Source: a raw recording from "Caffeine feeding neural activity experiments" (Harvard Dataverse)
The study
Five starved, tethered female Drosophila were imaged in 4-min trials before, during and after drinking sucrose alone (one fly) or sucrose with 8 mg/ml (one) or 40 mg/ml caffeine (three). Controls are pre-feeding trials and the sucrose-only fly; trials of one fly are repeated measures.

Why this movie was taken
A whole trial of high-caffeine fly 3 (starved 21-23 h) on an air-supported ball, starting 5.1 min after the start of its feeding trial (40 mg/ml caffeine + 8 mg/ml sucrose). It was not chosen for any event. Top left: two-photon cross-section of the cervical connective, axons between brain and nerve cord, dorsal up (inferred), paired giant fibres at the dorsal midline; pan-neuronal GCaMP6f (green, calcium) and tdTomato (magenta, anatomy), not motion-corrected, 0.48 µm/px across. Top right: motion-corrected dF/F, black 0 or less, blue 40%, red 100%, orange 200%, yellow 300%, white 400% or more; F0 from this trial's dim frames; residual motion can mimic signal, mainly at edges. Bottom: synchronised side camera, head right, scale unknown, time-averaged so steps are not resolved. 243 frames, 0.986 s each, 0-239.5 s; each averages 16 scans.

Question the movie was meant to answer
What do connective calcium signals and the fly's behaviour look like in this trial after feeding, and are they related in time?

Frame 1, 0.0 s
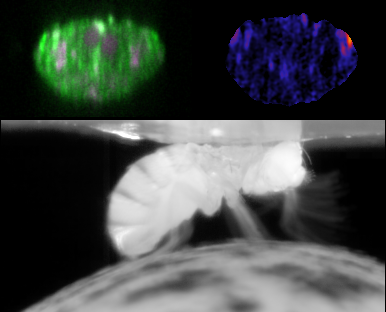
The cervical connective is the fly's neck cable: descending axons carry commands from brain to the leg, wing and abdominal circuits of the nerve cord, while ascending axons report body state and movement back. The section cuts these axons crosswise, with the two giant fibres, the large escape axons, standing out at the dorsal midline as discs with tdTomato but little GCaMP6f signal. GCaMP6f brightens when calcium enters active axons, but a pan-neuronal label cannot say which direction a given signal travels. Caffeine blocks adenosine receptors in mammals and can also act on ryanodine receptors and phosphodiesterases; in flies its wake-promoting action needs dopamine rather than the one known adenosine receptor (PMC4751479). This trial asks whether axonal calcium changes after feeding and whether it follows behaviour.

The fly is already active: its forelegs smear into a fan ahead of the head, probably rubbing each other, while the other legs blur over a ball that is still turning. The abdomen is rounder than in most of this fly's unfed trial, which fits a recent meal, though abdominal curling could look alike. Weak dF/F, around 15%, spreads through the connective, with about 35% near the ventral midline. Stronger dF/F sits at the dorsolateral margins, reaching about 200% on one side. Those could be axons active with leg movement, but residual motion at the edge could mimic part of it.

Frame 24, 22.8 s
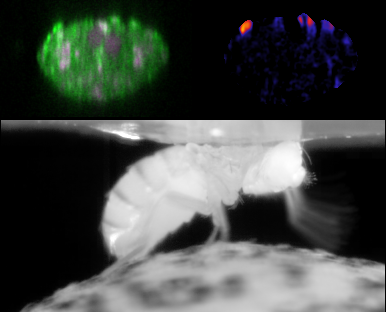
The fly goes from foreleg rubbing to about 15 s of leg-driven ball movement, probably walking, and back to foreleg rubbing. Over 1-3 s its forelegs fan above a still ball, so the sweep at 0 s was probably rubbing too. From 4 to 19 s the legs blur beneath the body over a streaked ball. By 19.8 s the forelegs sweep again, and at 22.8 s the hindlegs are braced back.

Axons across the connective become active with the moving phase. A cluster near the ventral midline, ventral to the giant fibres, is silent during rubbing, averages about 60% at 8.9 s, falls near 10% at 14.8 s as the hindlegs reach back, recovers, and is silent again by 20.8 s. Spots on each side follow a similar course. This points to a walking-related population, though whether it commands or reports movement is unresolved.

At 6.9 s a dorsal spot beside the midline flares to about 250% with a neighbour and outer lateral spots, while the hindlegs streak behind the abdomen. At 22.8 s, instead, a dorsolateral patch exceeds 200% with smaller dorsal spots. GCaMP6f there rises about 2.5-fold but tdTomato only 1.2-fold, so calcium entry is likelier than motion alone. The giant fibres show no clear rise.

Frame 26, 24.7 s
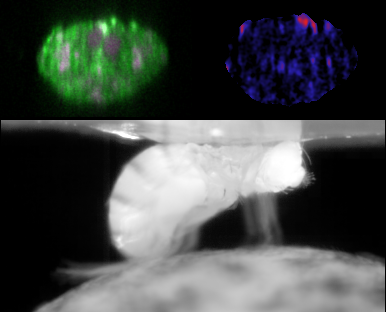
The fly breaks off its foreleg sweep and shifts its weight. At 23.8 s all the legs and the ball's pattern blur. By 24.7 s the forelegs are down under the head, the middle legs are drawn back beneath the abdomen, and the hindlegs smear out behind it over a slower ball. This could be hindleg rubbing while the front legs take the load, or a backward push; averaged frames cannot separate them.

Weak dF/F returns across the connective interior, faintly at 23.8 s and more clearly at 24.7 s. This fits many axons being recruited, by descending commands or ascending leg feedback, when several legs change posture. GCaMP6f delay and one-second sampling hide which came first.

The dorsolateral patch dims while the one near the dorsal midline broadens, so the dorsal signals do not simply track foreleg sweeping. They remain open to edge motion, as the body shifted too. The giant fibres still show no clear rise.

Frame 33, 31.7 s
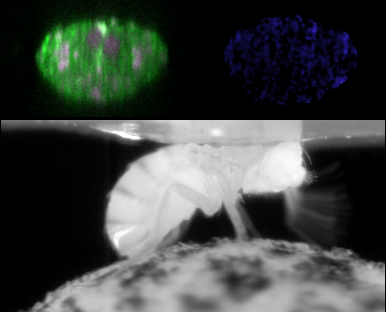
The fly goes from leg-driven movement of the ball back to a braced stance with the forelegs free. Through 29.7 s the legs stay blurred and the ball keeps moving; the hindlegs smear far behind the abdomen, most strongly at 27.7 s, while stepping becomes clear at 28.7 s, so hindleg work and walking probably follow each other. By 30.7 s the forelegs fan ahead over a nearly still ball, and by 31.7 s they sweep in front of the head, probably rubbing.

A ventral midline pair, ventral to the giant fibres, climbs from about 20% at 24.7 s to over 50% at 28.7 s, with a mirrored spot on each lateral side, and is gone at 31.7 s. The mirrored arrangement suggests left-right partner axons recruited with stepping. Weak interior dF/F also fades over 30.7-31.7 s; GCaMP6f decay blurs the exact timing.

The dorsal spot peaks near 200% at 25.7 s, fluctuates, then disappears during vigorous foreleg movement, so foreleg rubbing itself does not recruit it. The connective's dorsal outline smooths as it vanishes, so a posture-related shift may contribute. The giant fibres show no clear rise.

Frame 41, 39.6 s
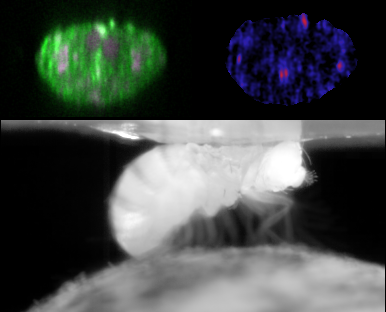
The fly grooms with its forelegs, probably extends its proboscis, then returns to whole-body leg movement, probably walking. Through 36.6 s the middle and hind legs brace on a nearly still ball while the forelegs sweep. At 34.6 s the sweep rises to the front of the head, so rubbing probably alternates with head cleaning. At 37.6 s a visible foreleg is planted and a blunt column protrudes beneath the head. By 38.6 s the legs work beneath the body and the ball's pattern is smeared.

Interior dF/F stays low during grooming and proboscis extension. The section also blurs at 32.7-33.6 and 37.6 s, so weak axonal signal there could be lost; the patches at 34.6 s sit mainly at a distorted margin and are doubtful. With the switch, weak signal spreads through the connective, and the midline pair ventral to the giant fibres jumps from nothing to about 40%, then 50% at 39.6 s, with a spot on each side laterally.

Their mirrored arrangement and return with stepping support left-right partner axons recruited with walking, harder to explain by edge motion. The dorsal spot also brightens in GCaMP6f, but beside a notched margin. Whether the axons command or report movement is unresolved. The giant fibres show no clear rise.

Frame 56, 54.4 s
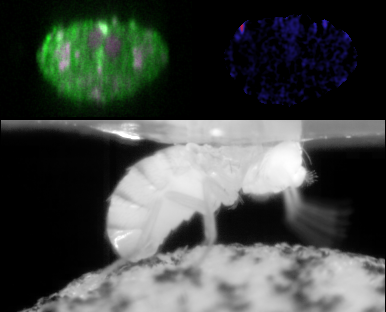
The fly sustains whole-body leg movement, probably walking, for about 12 s before returning to foreleg grooming. Through 51.5 s its legs blur and the ball's pattern smears, though less at 51.5 s, suggesting slowing. By 54.4 s the middle and hind legs brace on a still ball while the forelegs fan below the head, probably rubbing.

Interior dF/F lasts through walking and is nearly gone at 54.4 s. The midline pair ventral to the giant fibres stays near 40% from 38.6 to 45.5 s, dips to about 25% at 46.5 s, returns to about 40% at 50.5 s and is silent at 54.4 s. Those axons are therefore active throughout walking rather than only at its start, which fits ongoing drive or ongoing leg feedback.

The dorsal spot flares to about 180% over 47.5-48.5 s with a neighbour beside it, while the hindlegs streak behind the abdomen. The usual lateral spots fade in those seconds and others appear farther out, so a different set of axons may join, although a change in the section could contribute. The dorsal spot vanishes by 51.5 s, before walking clearly ends. One dorsolateral edge patch appears with grooming, as at 22.8 s, but could be motion. The giant fibres show no clear rise.

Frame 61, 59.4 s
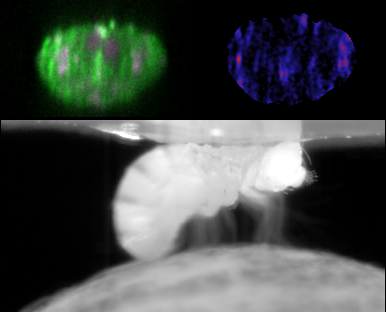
The fly lowers its forelegs and starts whole-body leg movement, probably walking. The forelegs sweep through 56.4 s; at 57.4 s the sweep fades as they reach down to the still ball. At 58.4 s all the visible legs blur and the ball's pattern smears, and both stay so at 59.4 s.

Interior dF/F is very low during the last seconds of grooming, then rises across the connective at 58.4 s and strengthens at 59.4 s. The midline pair ventral to the giant fibres and the spots on each side return with it, as at about 39 s. This repeat strengthens the case for a population recruited with walking, although the connective also changes shape slightly at the switch. No clear interior rise precedes movement at 57.4 s, but one-second averages cannot separate command from leg feedback.

The dorsolateral patch vanishes by 55.4 s while grooming continues, so it is not a steady grooming signal. A small dorsal spot brightens at 59.4 s at the margin and remains doubtful. The giant fibres show no clear rise.

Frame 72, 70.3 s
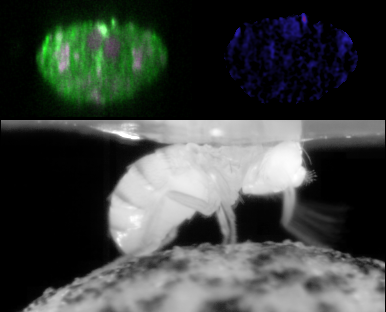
The fly keeps up whole-body leg movement, passes through hindleg work, steps again and then stops to work its forelegs. Its legs and the ball's pattern blur through 69.3 s. From 65.3 to 67.3 s the hindlegs also smear out behind the abdomen, as at 24.7 s, suggesting rubbing or backward pushes. By 70.3 s the middle and hind legs brace on a still ball while the forelegs fan ahead, probably rubbing.

The ventral midline axons change with the leg program while the ball keeps moving: from about 50% at 64.3 s they fall to 10% at 67.3 s during the hindleg phase, recover with the lateral spots to about 35-40% at 69.3 s as stepping resumes, and are lost at 70.3 s. This fall and recovery suggests a tie to stepping rather than to ball motion alone; commands and leg feedback both remain possible.

The dorsal spot flares to about 200% over 63.3-65.3 s and vanishes by 66.3 s, though edge motion remains possible. At 70.3 s a faint rounded patch appears near the bright dorsal midline spot, just dorsal to the giant fibres; it is too weak to call giant-fibre activity.

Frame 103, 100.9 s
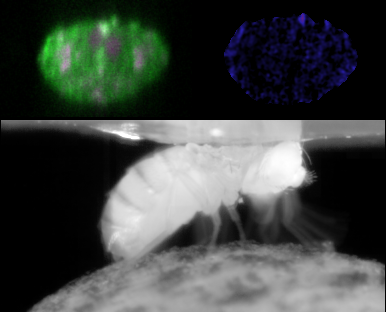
The fly walks for most of this period, probably extending its proboscis at three halts or slowdowns, and ends in foreleg grooming. At 71.3-72.2 s, on a nearly still ball, a blunt column protrudes beneath the head; briefer ones appear with foreleg sweeps at 82.1 and 92.0 s. Between them its legs blur over a smeared ball. Over 94-97 s the hindlegs smear behind the abdomen, and from 98.0 s the forelegs fan, probably rubbing, while the abdomen stretches back and down.

The ventral midline axons and lateral spots are active through stepping, at about 35-50%, and the midline pair drops to near baseline at 72.2, 82.1 and 92.0 s. The pair is also weak in most hindleg smears, including 90.1 and 94-95 s. These repeated interruptions strengthen a tie to ongoing stepping. Interior dF/F is low through 100.9 s.

The dorsal spot stays high over 94-97 s, peaking near 240% at 96.0 s with a weaker neighbour lateral to it. GCaMP6f there more than doubles while tdTomato rises by about a third, so calcium entry in a few axons is likely, with some motion added. Similar hindleg smears at 85.1 and 90.1 s lack this peak, so hindleg extension alone does not explain it. The giant fibres show no clear rise.

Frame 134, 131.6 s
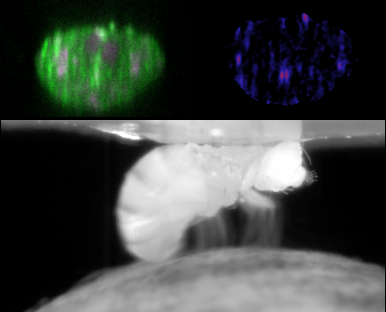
The fly alternates between walking, posterior leg work and two bouts of foreleg grooming, and the axons active in its neck differ between them. At 101.9-106.9, 122.7-126.7 and 131.6 s its legs blur beneath the body over a moving ball, probably walking apart from a brief foreleg sweep at 125.7 s, and the ventral midline axons and lateral spots are active; by 131.6 s the midline pair is clearly resolved. Over 108.9-111.8 s the hindlegs smear behind the abdomen while forelegs and tucked middle legs take the load, probably rubbing or pushing. The midline signal is still about 35% at 109.9 s but only 13% at 111.8 s, so it weakens within this phase rather than at its first smear. It is also weak at 121.7 s, in a similar posture with less smear.

This recurring contrast suggests that the midline axons follow walking rather than leg movement in general. Whether they carry commands or leg feedback is unresolved.

During foreleg rubbing at 114.8-118.8 and 127.7-129.6 s the connective is nearly silent. A rounded dorsal patch at 110.8 s resembles that at 70.3 s, despite different behaviour. The dorsal spot flares at 107.9 s and is also active at 131.6 s, so it is not specific to hindleg work. The giant fibres show no clear rise.

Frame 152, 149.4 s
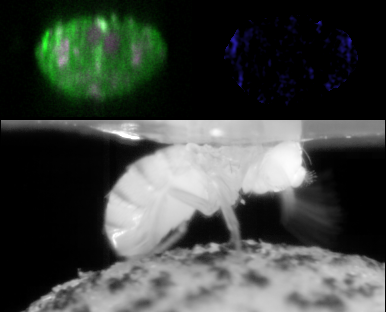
The fly passes from walking through a bout of hindleg work and a last brief step cycle to foreleg grooming. Through 136.6 s its legs step, at first over a slowing ball, and the ventral midline axons stay active at about 35-45%. From 137.6 to 146.5 s the hindlegs smear behind the abdomen, most strongly at 138.6-139.5 s, while the ball keeps moving at varying speed, probably rubbing or pushing mixed with stepping. The midline pair then drops to about 10%, apart from a partial return at 142.5-143.5 s. At 148.5 s, with the hindleg smear nearly gone, the pair and its lateral spots return to about 25-40%, and they are silent once grooming starts at 149.4 s. This supports a tie to walking rather than to leg movement in general.

The dorsal spot is strong at 134.6 s, nearly vanishes at 137.6 s, returns with a neighbour from 138.6 s and fades by 146.5 s. As hindleg work continues after its second rise and fall, these axons do not mark the hindleg program as a whole, though connective shifts could contribute.

At 149.4 s the middle and hind legs brace on a still ball and the forelegs sweep. The interior is near baseline, with weak signal along both lateral margins, where motion remains a possible cause. The giant fibres show no clear rise.

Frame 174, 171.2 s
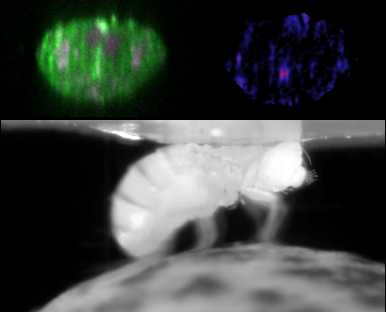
The fly goes from foreleg grooming through walking and hindleg work to a full stand and then back to walking, probably extending its proboscis at both halts. At 153.4 s the visible forelegs are nearly planted on a still ball and a blunt column protrudes beneath the head; the same happens at 168.2 s, and at 169.2 s the fly simply stands. The connective interior is nearly silent both times, although the section also shifts and blurs at the extensions, which could hide weak axonal signal.

Over 156.4-159.3 s all the legs step over a streaked ball, and the midline pair and lateral spots run at about 25-45%. Over 160.3-166.3 s the hindlegs smear behind the abdomen, probably rubbing or pushing, and the pair falls to 4-19%. Diffuse signal and a strong dorsal spot at 160.3-161.3 s give way to near-silence at 164.3 s, so dorsal activity is not a steady companion of hindleg work. Leg movement alone does not guarantee a detectable population signal.

The legs change pattern by 167.3 s, just before the stand. Movement resumes at 170.2 s with the midline still silent, and a resolved pair at about 45% appears at 171.2 s. This supports walking-linked axons, though commands and feedback remain inseparable. A weak rounded patch overlies the bright dorsal midline spot; the giant fibres show no clear rise.

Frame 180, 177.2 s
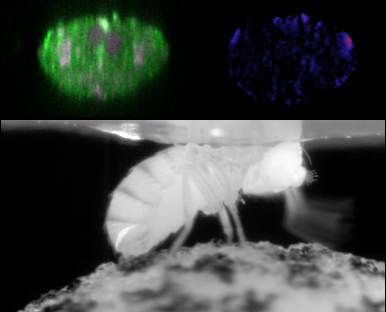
The fly halts and restarts walking before settling into foreleg grooming, and the ventral midline axons follow the interruption. They are active at about 45% while the legs step through 172.2 s, then weaken at 173.2 s as the forelegs sweep ahead and the ball slows. At 174.2 s, with mixed leg movement, they fall below 10%, then return to about 40% with lateral spots when stepping resumes at 175.2 s. This fall and return within about 3 s strengthens the link to walking. At 176.2 s the signal is lower, about 28%, over a smeared ball, but the forelegs are already fanning, so that second mixes walking and grooming; whether these axons also scale with ball speed is open, and commands and leg feedback both remain possible.

By 177.2 s the rear legs brace, the forelegs fan, probably rubbing, and the interior is quiet. Dorsolateral margin patches on both sides strengthen over 175.2-176.2 s, before this full stop, then dim; a rounded dorsal midline patch also brightens at 176.2 s. They could reflect axons active in the changeover, but posture-related edge motion is equally plausible. The giant fibres show no clear rise.

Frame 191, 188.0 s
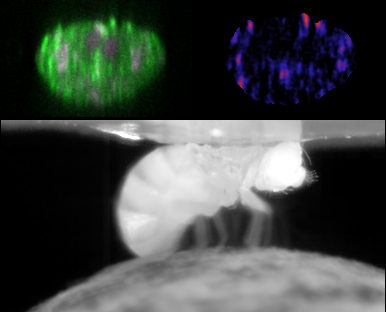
The fly grooms with its forelegs for about 8 s, then switches to whole-body stepping, probably walking, and its ventral midline axons rejoin with the switch. Through 185.1 s the rear legs brace on an almost still ball while the forelegs sweep, rising toward the head at 179.1 and 184.1 s, probably alternating rubbing with head cleaning. The connective is nearly silent throughout, so vigorous foreleg work recruits little detectable activity here. The dorsolateral patches largely fade by 179.1 s while grooming continues, so they do not encode it.

At 186.1 s the legs and ball blur, and midline and lateral signals appear. The midline pair averages about 20% at 186.1 s and 46% at 187.0 s, then holds at 188.0 s, with spots lining both lateral sides and the abdomen drawn forward and rounded. GCaMP6f lag and a stepping start partway through a frame could explain this one-second rise without growing recruitment; commands and leg feedback remain inseparable. The dorsal spot and its neighbour also rise, though posture shifts the connective. The giant fibres show no clear rise.

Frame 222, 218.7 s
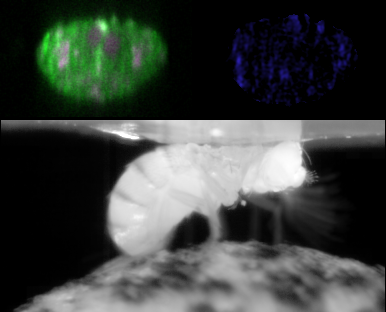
The fly moves from walking into hindleg work, grooms with its forelegs, steps again, and ends in a second foreleg bout. Over 189-191 s it steps and the midline pair holds near 45%. At 193.0 s hindlegs smear behind the abdomen while the other legs work over a fast ball, with diffuse dF/F around the midline. By 196.9-198.9 s this hindleg smear is stronger, probably rubbing or pushing, and the midline pair falls to about 2% at 197.9 s although legs and ball still move vigorously. Tissue blur does not explain this, as the section stays sharp. It fits the earlier hindleg bouts, in which these axons also weaken, and supports a tie to the stepping program rather than to leg or ball movement.

During foreleg rubbing at 203.9 s the interior shows only faint, scattered signal, but weak dorsal spots and one dorsolateral patch, above 200%, are active. GCaMP6f in the patch more than doubles while tdTomato rises under a fifth, so calcium entry is likely; it is much weaker at 204.9 s and absent from the rubbing at 218.7 s, so it does not encode grooming itself. Stepping at 205.9-212.8 s brings midline signal back at about 25-35%.

At 213.8-215.7 s hindleg movement again accompanies a weak midline signal. The giant fibres show no clear rise.

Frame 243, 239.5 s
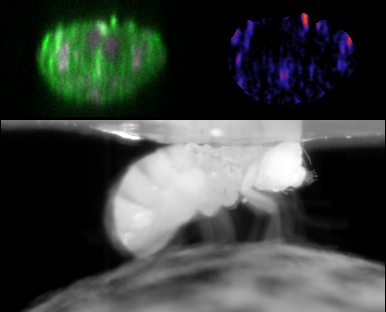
The fly breaks foreleg rubbing with two probable proboscis extensions and two short walking bouts, and ends walking. At 225.6 s all visible legs are planted on a sharp, still ball while a blunt column protrudes beneath the head; it reappears at 233.6-234.6 s as rubbing stops. The connective is almost silent both times, as during the rubbing before them, though the section also shifts and blurs. Such extensions occur in this fly's unfed trial too, so they cannot be tied to caffeine.

Steps at 227.6-228.6 s bring weak midline signal. At 229.6 s the hindlegs reach behind the abdomen with diffuse dF/F and a dorsal spot, then stepping at 230.6-231.6 s brings the pair near 40%. Paired dorsolateral patches accompany rubbing at 221.7 and 232.6 s, but recur during stepping at 239.5 s, so they are not grooming-specific and may be edge motion. In the last walk the pair is weak in the first second (235.5 s), as at other onsets, then holds near 40%, peaking around 75%, with lateral spots to 239.5 s.

Across the trial, ventral midline activity follows walking, averaging about 36% against 17% in hindleg work and 3% in foreleg grooming. Commands and feedback remain inseparable, the giant fibres show no clear rise, and the unfed trial has the same pattern, so nothing here needs a caffeine effect.

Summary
The cervical connective carries descending commands from the brain to the nerve cord and ascending reports back. GCaMP6f shows calcium in these axons but not which way their signals travel. The fly alternated among probable walking, hindleg rubbing or pushing, and foreleg grooming, with brief halts at which it often seemed to extend its proboscis (37.6, 72.2, 82.1, 92.0, 153.4, 168.2, 225.6, 233.6-234.6 s).

In walking, weak dF/F spread through the connective, and a mirrored axon pair near the ventral midline with spots on each side stood out (8.9, 39.6, 59.4, 131.6, 171.2, 188.0, 239.5 s). The midline region averaged about 36% in walking, 17% in hindleg work and 3% in foreleg grooming. Its GCaMP6f rose about 1.5- to 1.7-fold while tdTomato barely changed, so this is calcium rather than motion. Halts were nearly silent, though the section also blurred at several proboscis extensions.

A dorsal spot beside the midline flared to about 180-250% at 6.9, 25.7, 47.5, 64.3, 96.0 and 107.9 s. I saw no connective-wide surge and no clear giant-fibre rise. Interior dF/F was highest in the first 12 s and then lower, but the unfed trial declined similarly.

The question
Yes, behaviour and axonal calcium are related in time. Over 13 movement onsets the midline pair went from about 1% to 18% in the first second and 34% in the next; the interruption at 172-175 s and the hindleg phases at 65-68 and 197.9 s show it leaving and, when stepping resumes, returning. Half-strength seconds (176.2, 235.5 s) fall at behavioural changeovers.

One-second averages and GCaMP6f delay hide whether axons or legs changed first. In other recordings most descending neurons that encode a behaviour encode walking and none best encoded foreleg rubbing or posterior movements (PMC9605690); ascending neurons also mostly encode walking (PMC10076225). Either could explain this.

The same fly before feeding shows the same pair with the same ranking (about 37%, 10% and 5%), and the sucrose-only fly also has more interior signal when its ball moves. The walking link therefore does not need caffeine. Baselines are set per trial, so absolute levels cannot be compared, and one trial of each cannot exclude a smaller caffeine effect.

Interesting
1. The ventral midline pair follows stepping, not leg or ball movement in general: it weakens in hindleg work while the ball still turns. It may carry walking drive or leg feedback. I am confident in the walking link and unsure of its direction. Faster imaging with leg tracking, then recording and silencing sparsely labelled ascending or descending neurons, would test this.

2. The dorsal flares bring a repeatable set of axons: the spot, a neighbour, outer lateral spots and a more dorsal midline cluster, distinct from the usual walking pattern. In the six strongest, the hindlegs streak behind or above the abdomen, so the set may serve a posterior leg movement. Similar streaks at 51.5, 144.5 and 196.0 s had weak dorsal signal. GCaMP6f doubled but tdTomato also rose by a third, so I have moderate confidence in the calcium and low confidence in the cause. Registered ratio imaging with hindleg tracking would test it.

3. Proboscis extension recurs at halts and leaves the connective interior almost silent. Other work found ascending neurons that report proboscis extensions (PMC10076225), so a few axons could be missed here, especially when the section blurs. Extensions also occurred before feeding. Close-up proboscis video, paired with brain and connective imaging, would test it.

